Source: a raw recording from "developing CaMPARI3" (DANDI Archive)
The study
CaMPARI is a fluorescent calcium sensor that violet light converts permanently from green to red while calcium is high. It also dims reversibly on binding calcium, the opposite sign to GCaMP. To develop CaMPARI3, the authors expressed CaMPARI1 and candidate variants in mice with viral vectors and compared them by two-photon imaging of living visual cortex.

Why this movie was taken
It is one of many recordings made to compare variants. Mouse phpV17-2 (P60, sex not recorded) expresses CaMPARI1 variant 17 after retro-orbital injection of a PHP.N-capsid virus. Imaging is at 950 nm, 80 µm deep, during visual stimulation of unstored type and timing. Left: fluorescence; active neurons should darken. Right: same area, fall below each pixel's 85th percentile in this clip, in noise units (1 black, 10 white); a calcium rise would appear white. The clip covers 0 to 59.6 s, 150 frames 0.4 s apart, each averaging 12 raw frames (30 Hz), from the first 1800 of 9640. It is smoothed in time and space, more on the right. The 172x172 px crop was placed using the authors' traces, not at random. No scale; orientation uncertain. Motion and bleaching are uncorrected; noise, movement, bleaching, stray light or vessel shadows can also show. No structure is labelled.

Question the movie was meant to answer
Does this variant's fluorescence change in visual cortex during visual stimulation, and if so where and when?

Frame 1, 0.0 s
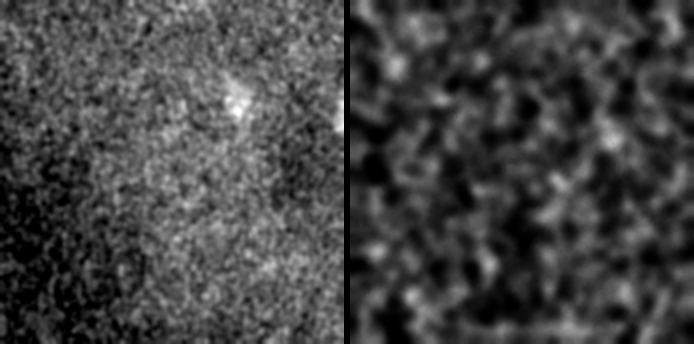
The tissue is superficial visual cortex in a living mouse. At 80 µm this is probably layer 1, where apical dendrite tufts of deeper pyramidal neurons meet incoming axons among sparse interneurons. PHP.N capsids are neuron-favouring and reach the brain from blood, so many of these processes probably carry the sensor. In CaMPARI, calmodulin and its target peptide are coupled to a circularly permuted, Eos-derived fluorescent protein. When spikes or synaptic input open calcium channels, calcium-loaded calmodulin grips the peptide and reversibly dims the green form; pumps and buffers then clear calcium and brightness returns. Lasting conversion would also need violet light, so the question here is whether visual drive produces that dimming.

At the start, the neuropil glows diffusely, as expected of many sensor-filled processes too fine to resolve. One compact brighter body, and another cut off at the edge, could be a small soma, a thick dendrite or an autofluorescent deposit. The broad dark region is probably a vessel or its shadow, or weakly labelled tissue. The fluorescence-drop map is patchy, and the stronger patch near the compact body is beside it, not on it, so the pattern looks like noise. Its average, about four noise units over labelled and weakly labelled tissue alike, means the whole field starts below its own bright level. Shared calcium, light or focus could cause that, so no local response can be assigned yet.

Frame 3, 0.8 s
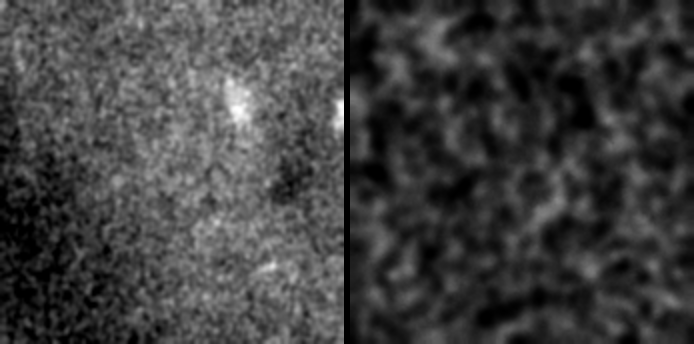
The labelled tissue brightens over this first 0.8 s, the direction expected if its sensor were releasing calcium. Neuropil around the compact body gains about 2%, while the weakly labelled region does not brighten, and the average of the fluorescence-drop map falls mainly where there is label. Many axons and dendrites clearing calcium together could do this, but so could better light transmission or a shift in focus, because weakly labelled tissue has little signal to gain. Some of the map's fading is also noise falling as time-smoothing gains more frames after the clip's start.

No part of the cortex shows a convincing calcium rise. The compact bright body stays bright and looks more clearly elongated, so it shows no sign of the dimming expected if its sensor were binding calcium. A short, thin bright streak elsewhere in the neuropil also stands out better, and is probably a stretch of labelled neurite emerging from the grain. One faint curved band persists in the map below the bright body while weakening. It could be a process whose calcium is recovering, but smoothing links neighbouring frames and no distinct dark structure matches it, so it remains unassigned.

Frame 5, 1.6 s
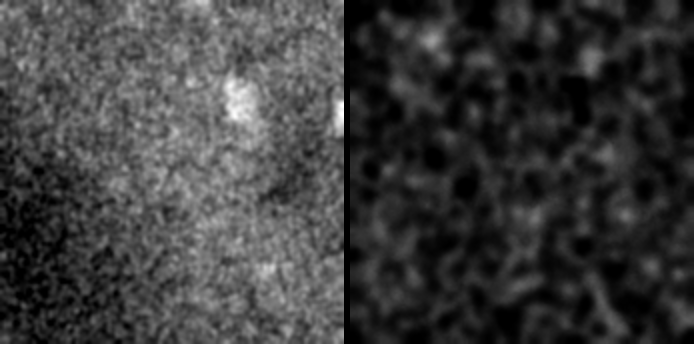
The cortex still gives no convincing calcium rise; it goes on brightening. The neuropil gains about another 1%, and the compact bright body gains more, standing about a tenth further above its surroundings by 1.6 s as it looks broader and rounder. Sensor letting go of calcium would brighten this way, but a change of outline along with brightness suits slight movement through focus at least as well. The short bright streak, which I called a probable neurite, fades to a faint spot by 1.6 s. Calcium entry could dim a neurite, but the fluorescence-drop map stays dark there, so fleeting noise or a process shifting out of focus fits better.

A small dark patch between the bright body and the streak also lightens. Sensor releasing calcium would brighten this way, but the map was never distinctly raised there, and blood flow or movement could do the same.

The curved band breaks into faint spots as the map fades with the general brightening, so it was probably not a distinct process. A thin, straight band emerges near the lower edge by 1.6 s. It is neurite-like in shape, but it is weak and matches no clear darkening.

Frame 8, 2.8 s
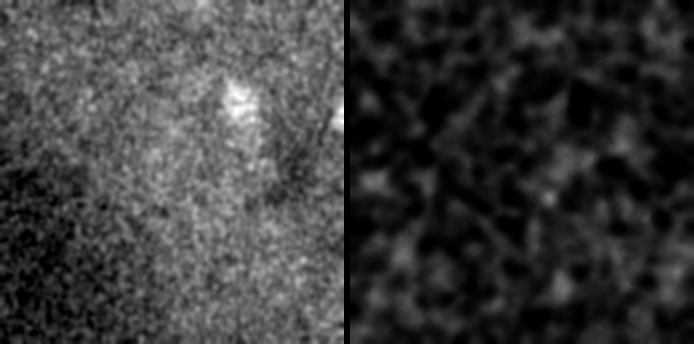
The visual cortex still shows no calcium rise that I would assign to a neuron. The compact bright body stays bright, and the fluorescence-drop map is nearly black over part of it, so the sensor there is near its brightest level for the clip, as expected at low calcium.

In the neuropil, the thin band near the lower edge is almost gone by 2.4 s, which weakens the idea that it was an active neurite. A short vertical band in central neuropil is clearest at 2.0 to 2.4 s, then fades as weak patches grow beside and below it. A dendrite segment or a group of axons could produce such a brief signal, but these patches are no stronger than others elsewhere, and none matches a distinct darkening.

The dark patch below the bright body, which I described as lightening, is dark again by 2.8 s without a matching rise in the map. That earlier change was therefore probably fluctuation rather than calcium release from the sensor; a small vessel or its shadow remains possible.

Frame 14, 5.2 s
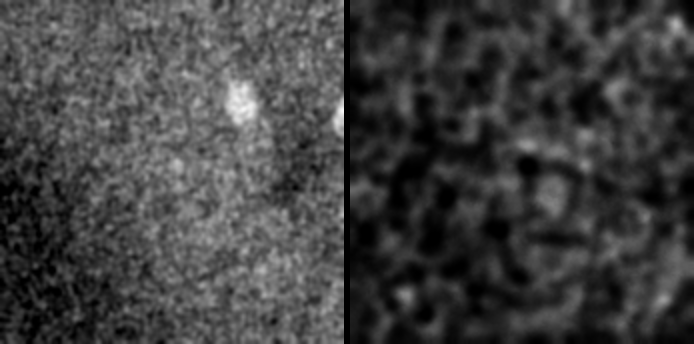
The neuropil may be starting a shared calcium rise, the first change here that goes beyond scattered patches. It first reaches its brightest state so far: the patches seen at 2.8 s fade, and by 4.0 s the fluorescence-drop map is at its darkest and black across the whole compact body. The map then lifts from 4.4 to 5.2 s, mostly in well-labelled neuropil and less over the dark region, while the neuropil dims slightly and the compact body looks smaller.

Many axons and dendrites driven together, by the stimulus or by a change in arousal, would load their sensor with calcium and dim it this way. However, the drop is weak, and a small shift in focus could produce it too. A rounded patch bordered by dark arcs appears in the neuropil below the compact body at 4.8 s and strengthens. It could be a local group of active processes, but the paired light and dark edges also suit tissue displacement. Recovery without a change in position would favour calcium.

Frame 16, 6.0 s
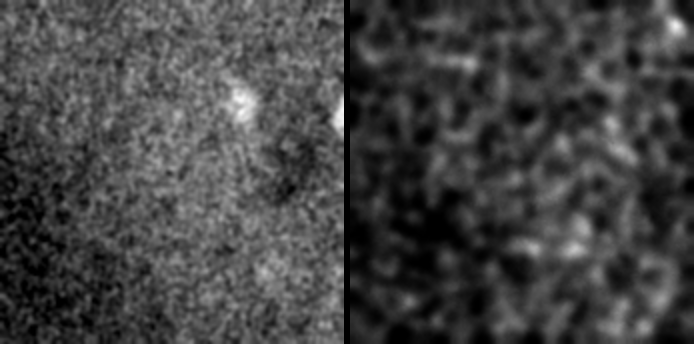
The neuropil's possible shared calcium rise continues, still weakly. The fluorescence-drop map lifts a little further across well-labelled neuropil and stays lowest over much of the dark region, as expected if many sensor-filled axons and dendrites were gaining calcium together. The compact body also looks smaller and dimmer by 6.0 s, but the map rises more along its flank than over its centre, so a slight shift in focus or position explains this at least as well.

The rounded patch breaks up by 6.0 s along with its dark borders, so it was probably fluctuation or displacement rather than a stable group of active processes. Two brighter spots replace it, just below. One overlies a small darkening in the fluorescence, so a short dendrite or axon segment could be loading calcium there, though the darkening is no deeper than the surrounding grain. Another spot, in the corner beyond the compact body, has strengthened since 5.2 s and now persists; its return to baseline would be the useful test.

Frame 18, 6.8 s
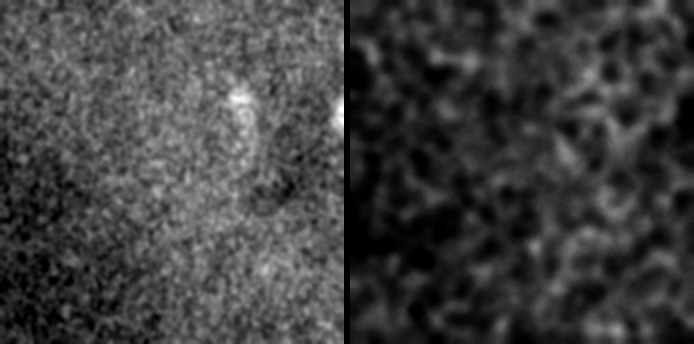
The neuropil's possible calcium rise is easing, but only slightly. By 6.8 s it has regained about a fifth of the brightness lost since 4.0 s. The fluorescence-drop map has darkened over much of the field, and the two spots below the compact body, still clear at 6.4 s, have broken into a faint arc. The corner spot, whose return to baseline I wanted to test, is also lost. These spots came and went within about a second and no clear dark process in the fluorescence brightened again, so smoothed noise fits them best.

The compact body does not recover with the neuropil. Its contrast with its surroundings falls by nearly another fifth, its bright core shrinks to a cap, and a curved, fainter tail brightens below it from 6.4 s. This could be a bent dendrite or process joined to a small soma coming into focus. Beside the tail, the dark patch spreads and a weak curved patch in the map matches it. Calcium entering the body would dim it but would not brighten its tail, so the paired change favours tissue or vessel movement and weakens the case for the earlier shared rise.

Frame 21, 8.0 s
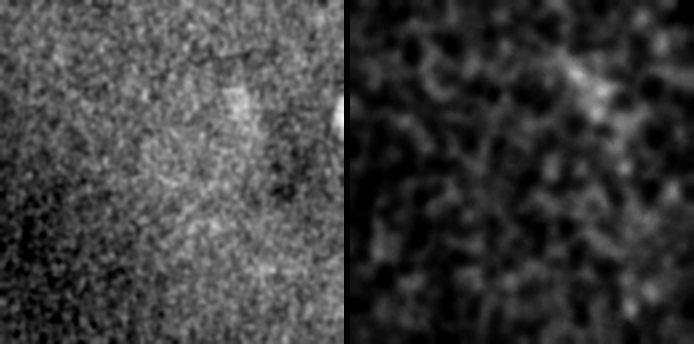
The compact body now gives the best candidate so far for a local calcium rise. Its dimming began with the neuropil's at about 4.4 s but has gone on after the neuropil stopped darkening, and by 8.0 s it has lost about half of its contrast with its surroundings. From 7.6 s a band in the fluorescence-drop map brightens across the body and its flanks, standing out from the rest of the field by 8.0 s. If it is a small soma or thick dendrite, calcium entering through open channels would load its sensor and dim it, but a fall lasting over three seconds would need sustained or repeated firing.

Focus drift or tissue movement remains at least as likely. The curved tail below goes on brightening slightly as the body dims, and the neighbouring dark patch changes shape. A thin dark line also appears just above the body, probably a capillary or a boundary brought into view. The surrounding neuropil is still below its 4.0 s level, with only part of the shared dimming recovered, so the body's drop is a local change on top of an unfinished shared one. Rebrightening with the same outline would favour calcium.

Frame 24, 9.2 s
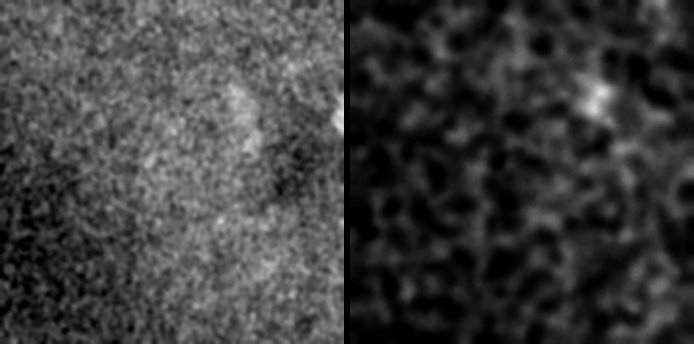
The compact body's possible calcium rise strengthens and becomes more localised. The diagonal band in the fluorescence-drop map contracts onto the body by 8.4 s, peaks at about 8.8 s and is only slightly weaker at 9.2 s. At 8.8 s the body has lost about 60% of the contrast it had at 4.0 s, and it looks patchy. A drop this deep, built over more than four seconds, is harder to dismiss as flicker. If this is a small soma or thick dendrite, sustained firing could hold calcium high enough to keep its sensor dim.

The curved tail argues for caution. It has brightened steadily since 6.0 s, about doubling its contrast, and its lower end forms a distinct spot by 8.8 s, where the map is dark. Neighbouring parts therefore change in opposite directions at the same time. Calcium could rise in the body alone, but tissue tilting or shifting through focus would explain both changes together. The surrounding neuropil neither dims further nor recovers, staying below its 4.0 s level, so there is no new shared response. The dark line above the body has faded, which weakens my capillary reading.

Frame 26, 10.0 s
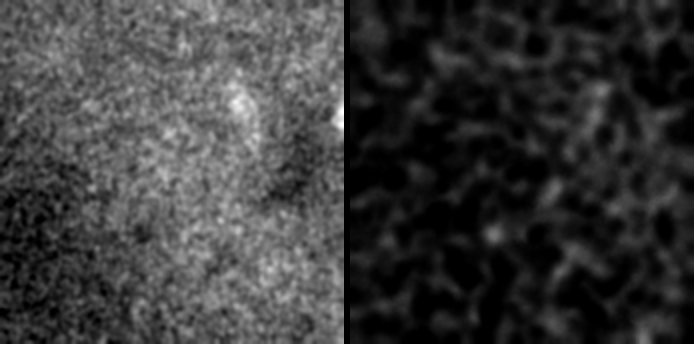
The compact body's candidate calcium rise is now reversing. The fluorescence-drop map over it weakens at 9.6 s and is reduced to a faint strip by 10.0 s, while the body's upper part regains a bright core and about a third of the lost contrast. If this is a small soma or thick dendrite, pumps and buffers would be clearing calcium, so calmodulin lets go of its peptide and the green form brightens. The parent CaMPARI1 lets go of calcium with a time constant of about 3.4 s in solution (PMC6202339), so recovery over seconds is plausible. The fall, however, took more than four seconds, so a single short burst would not explain it.

The recovery I set as a test is only partly met. The body returns in place, but as a narrow crescent running into the tail, with the remaining drop along its edges. That change of outline keeps a passing focus shift in play.

The neuropil also brightens broadly, completing most of its delayed return from the dimming of 4.4 to 6.0 s. One new spot in the map, beside the weakly labelled region, matches a small darkening at 10.0 s, but it is too brief to assign.

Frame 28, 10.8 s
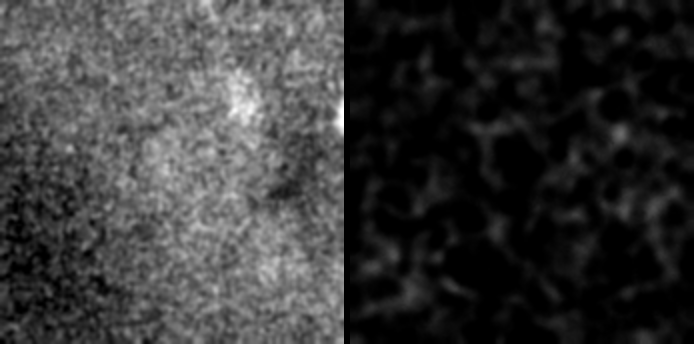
The compact body's candidate calcium rise has essentially ended. By 10.8 s the body is again a broad, bright patch, and the fluorescence-drop map over it is down to faint traces. If it is a small soma or thick dendrite, its pumps and buffers have returned calcium close to rest, leaving most of its sensor unbound and bright.

This meets the recovery test better than the narrow crescent did, but it does not settle the cause. The tail, which brightened all through the body's dimming, now loses over a third of its contrast as the body fills out. Sensor in one process would not be expected to mirror the body this closely, so a slight shift through focus explains the pair better. A small spot in the map also strengthens just beside the tail from 10.4 s; a neighbouring process could be gaining calcium, but movement would do this too.

The spot beside the weakly labelled region fades along with its small darkening, too briefly to separate from noise. The neuropil is now brighter than at any earlier time, so the shared dimming that began at 4.4 s has fully reversed.

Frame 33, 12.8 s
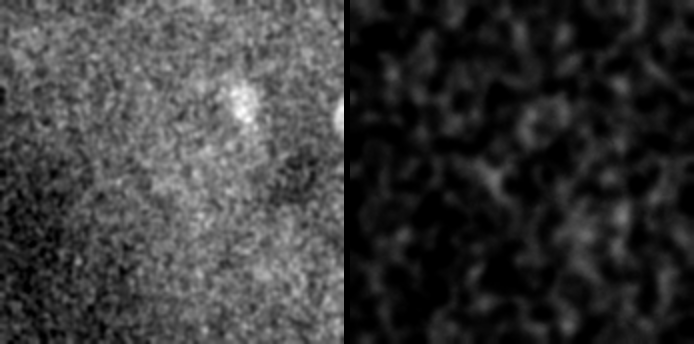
The neuropil may be starting a second weak, shared calcium rise. It first settles, with the fluorescence-drop map at its darkest around 11.6 to 12.0 s as the spot beside the tail fades. The map then lifts across much of the neuropil by 12.8 s, least over parts of the weakly labelled region, while the fluorescence dims by 1 to 2%. Many axons and dendrites driven together could load their sensor this way.

The compact body still looks bright, but it loses about 2%, much the same fraction as the neuropil around it. A matched fractional loss is what a change in excitation light, blood volume or focus would give, although calcium could also rise in both. Local movement remains possible: the dark patch below the body sharpens to a streak, then spreads again.

Within the lift, patches below that dark area strengthen, and two spots beside the body grow into a ring. Cytoplasmic sensor around a nucleus could form such a ring, but no matching soma is visible, so noise is at least as likely. With stimulus timing unknown, neither lift can be tied to vision.

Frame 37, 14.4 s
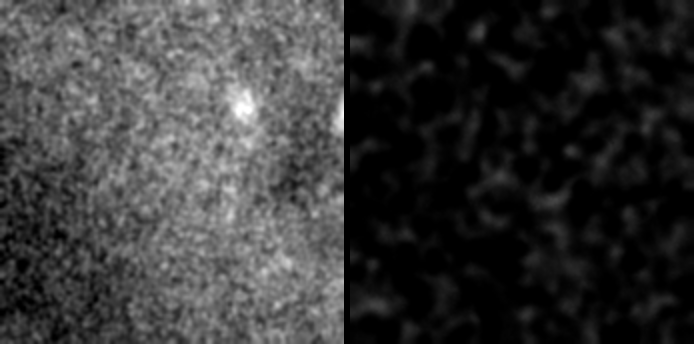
The neuropil's second possible shared calcium rise is ending. The lift in the fluorescence-drop map holds until about 13.2 s, then fades, mostly between 13.6 and 14.0 s, and by 14.4 s much of the field is near black while the neuropil is slightly brighter. If axons and dendrites had been driven together, their pumps and buffers would now be clearing calcium and freeing the sensor. This lift rose and fell within two to three seconds, whereas the first took about six seconds to reverse fully; their deepest points are about seven seconds apart. Repeated stimuli could do this, but so could spontaneous vessel-diameter oscillations, reported at around 0.1 Hz (PMC11023696); two weak episodes cannot separate them.

The ring beside the compact body opens into an arc by 13.6 s and is lost, so it was probably noise, not a soma. The body stays bright with a tighter core, giving no sign of a further calcium rise of its own. A faint bright streak emerges in the neuropil below it by 14.0 s, beside a weak curved band in the map; this adjoining pair again suits slight movement.

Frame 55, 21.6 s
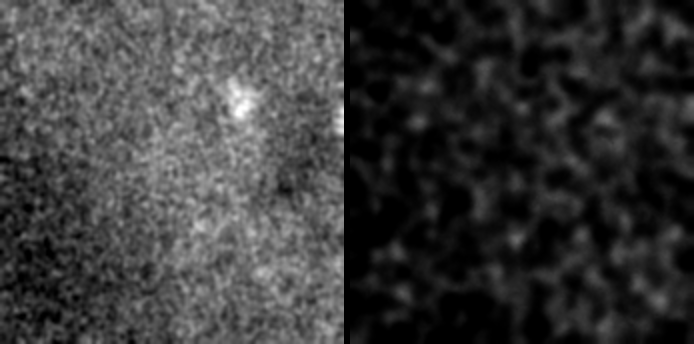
The neuropil begins a third weak, shared dimming, and it arrives quickly. The tissue is first quiet: scattered patches come and go without persisting, and at 19.2 to 20.4 s the fluorescence-drop map is nearly black, as expected if most sensor is calcium-free. By 21.6 s the map has lifted across much of the neuropil and the fluorescence is slightly dimmer. Axons and dendrites firing together could load their sensor within this 1.2 s. The onset comes roughly eight seconds after the second lift peaked, so recurrence is more plausible, but repeated stimuli, arousal and vessel oscillations could all recur this way.

The compact body remains bright but looks smaller, with a weak patch in the map along its flank, which leaves slight movement or focus shift possible. I earlier treated weaker lifts over the dark region as favouring calcium; proportional light loss would look similar, because dim tissue has less signal to lose.

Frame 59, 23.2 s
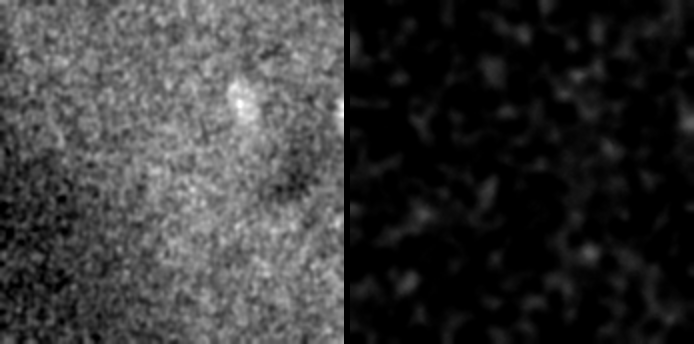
The neuropil's third shared dimming is already reversing. The fluorescence-drop map stays lifted through 22.0 s, weakens at 22.4 s and fades to scattered patches by 23.2 s, by when the neuropil has regained more than half of the lost brightness. If axons and dendrites had been driven together, calcium would now be leaving calmodulin. That return is fast for this sensor family: the parent CaMPARI1 releases calcium with a time constant of about 3.4 s in solution (PMC6202339). Unless this variant is quicker, a change in light or blood volume fits better. The episode lasts two to three seconds, like the second, and peaks eight to nine seconds after it. That strengthens the case for a slow recurring process, but does not separate visual drive from arousal or vessel oscillation.

The compact body does not recover with the neuropil: its contrast falls by nearly a fifth by 23.2 s as it becomes narrower and longer. The other bright body, cut off at the edge, also shortens, with a map spot beside its lower part. Calcium could dim part of a process, but two structures changing outline together suits a small displacement better. A new spot in the lower neuropil is too brief to assign.

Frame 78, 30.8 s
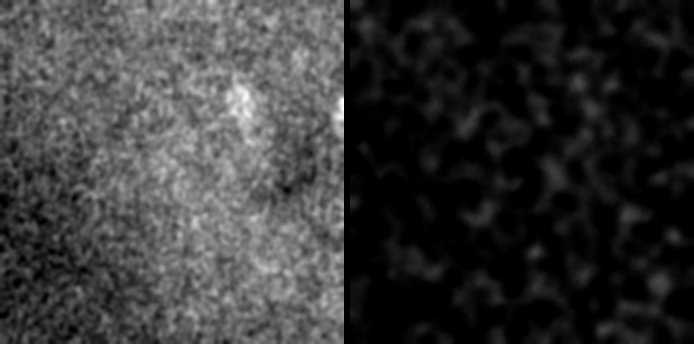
The neuropil dims weakly, recovers and dims again. The fluorescence-drop map lifts by 24.4 s, peaks near 24.8 s and is fading by 25.6 s. By 27.2 s it is almost black and the neuropil is brighter, as expected if most sensor had released its calcium. A second lift builds from 28.4 s, peaks near 29.2 s and persists to 30.8 s. Axons and dendrites driven together could load and clear calcium on this timescale. The 24.8 s dip follows the third episode by only about three seconds, but the one at 29.2 s falls seven to eight seconds after it, close to the spacing of the earlier episodes. A recurring process with extra fluctuations between its beats fits these times best.

The compact body takes part weakly: at 25.6 s it is dimmer beneath a faint map patch that outlasts the neuropil's lift, by 27.2 s it is bright and rounder, and by 30.8 s weak spots overlie it again. Calcium cycling in a small soma could do this, but its changing outline suits slight motion. The 24.8 s lift also reaches the weakly labelled region, so a fluctuation in light or blood volume remains plausible for it. Nothing yet ties these changes to vision.

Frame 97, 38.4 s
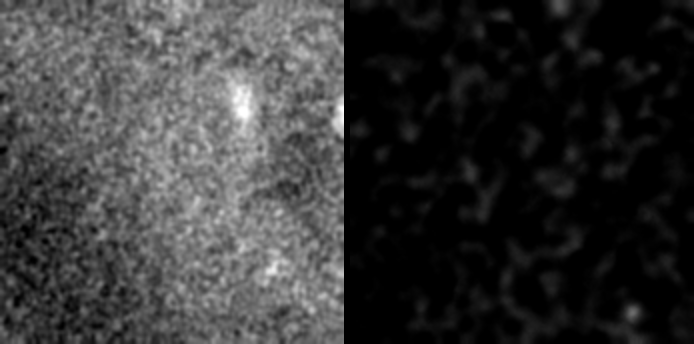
The neuropil's lift from 30.8 s reverses, and another weak, shared dimming follows. The fluorescence-drop map fades by 32.0 s and is darkest around 34.4 s, while the neuropil is brighter, as expected if its axons and dendrites held little calcium. By 37.2 s the map has lifted again, most clearly in the neuropil below the dark patch, and by 38.4 s it has mostly broken up. This dip is deepest near 37.6 s, about eight seconds after the last main one, so the recurrence continues. The weakly labelled region does not dim with it. A brief calcium load could do this, but so could proportional loss of light, which would barely show in dim tissue.

The compact body does not follow the neuropil. From about 31.2 to 33.6 s it is dim and diffuse under a faint map patch, having lost about a quarter of its contrast, its longest low since 8.8 s; yet it is bright during the 37.2 s lift. A small soma firing independently could behave this way, but the body also changes from round to broad to narrow, which suits movement through focus. By 38.4 s a bright spot appears in the lower neuropil with a map spot beyond it, not on it, so it shows no calcium rise. Nothing yet identifies visual drive.

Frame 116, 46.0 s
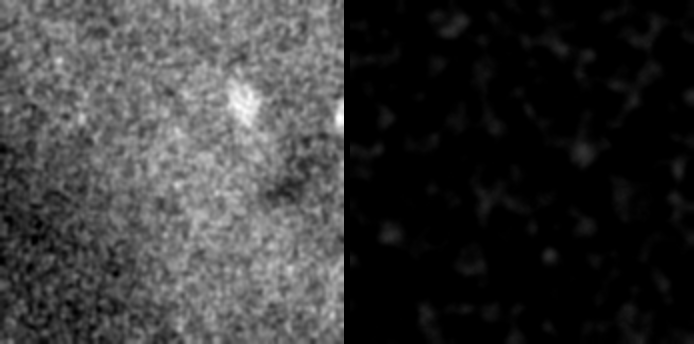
The neuropil dims weakly once more, then settles into one of its quietest stretches. The fluorescence-drop map darkens by 39.6 s, lifts slightly at 40.8 s and stays nearly black at 42.4 to 44.8 s, before faint patches return at 46.0 s. If its axons and dendrites carried calcium at 40.8 s, they had mostly cleared it by 42.4 s. A near-baseline map this late also argues against bleaching dominating the clip, since steady sensor loss would raise the map progressively.

The compact body shrinks and dims at 40.8 s beneath a map patch centred near its lower flank, then is bright and long again by 42.4 s. A brief calcium rise in a small soma is possible, but the altered outline again suits a shift through focus. The dark patch below it sharpens to a slanting streak by 43.6 s and persists, probably a vessel or its shadow. The lower bright spot from 38.4 s is lost by 39.6 s, so it was probably noise. No visual response is identifiable.

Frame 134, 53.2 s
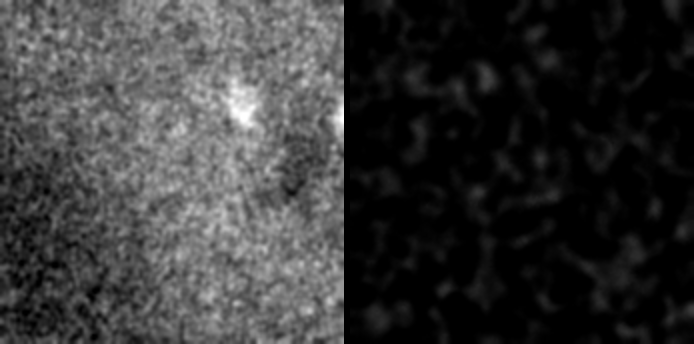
The neuropil reaches perhaps its brightest shared state at 50.8 s, then dims across the field. The fluorescence-drop map is sparse from 47.2 to 49.6 s, almost wholly black at 50.8 s, and patchy again by 53.2 s. The map makes this dimming look weak because the tissue has grown brighter through the clip and now sits well above the level the map measures from; the fluorescence itself has fallen by about 3%, as much as in the earlier large dips. Axons and dendrites clearing calcium together and then reloading it could do this. However, the fall this time includes the weakly labelled region, so a shared change in excitation light, blood volume or focus explains it at least as well.

The compact body keeps its contrast and dims only in proportion to the neuropil, so it shows no calcium rise of its own. A spot appears below it at 49.6 s and becomes a tail joined to the body at 50.8 s, then fades by 52.0 s. Its return near the earlier tail strengthens the dendrite reading I had weakened: probably a real process drifting through focus, although calcium-dependent dimming remains possible. Nothing yet identifies a visual response.

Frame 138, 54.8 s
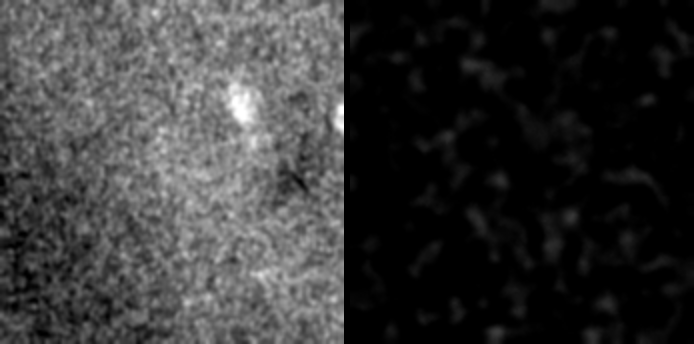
The neuropil's shared dimming reaches its deepest point near 54.0 s and starts to reverse. The fluorescence has then fallen by about 4% since 50.8 s, the largest field-wide fall of the clip so far, and it comes about eight seconds after the last slight dip near 45.6 s. The fluorescence-drop map strengthens across the field at 53.6 to 54.0 s, then fades to scattered patches by 54.8 s, though only about a third of the lost brightness has returned. Axons and dendrites could be clearing a calcium load, but the weakly labelled region has dimmed too, so a fluctuation in light, blood volume or focus fits at least as well.

The compact body dims by about the same fraction as the neuropil and is slightly sharper by 54.8 s, with no sign of calcium-bound dimming of its own. Its tail returns below it as a small spot from 54.4 s, supporting a real process that drifts in and out of focus. Over the same interval the nearby dark patch sharpens again into a slanting streak, and a curved band in the map lies along it. This is a rare map signal with a matching darkening, but the streak's earlier appearance suggests a small vessel or shadow coming into focus rather than an active neurite. No visual response is identifiable.

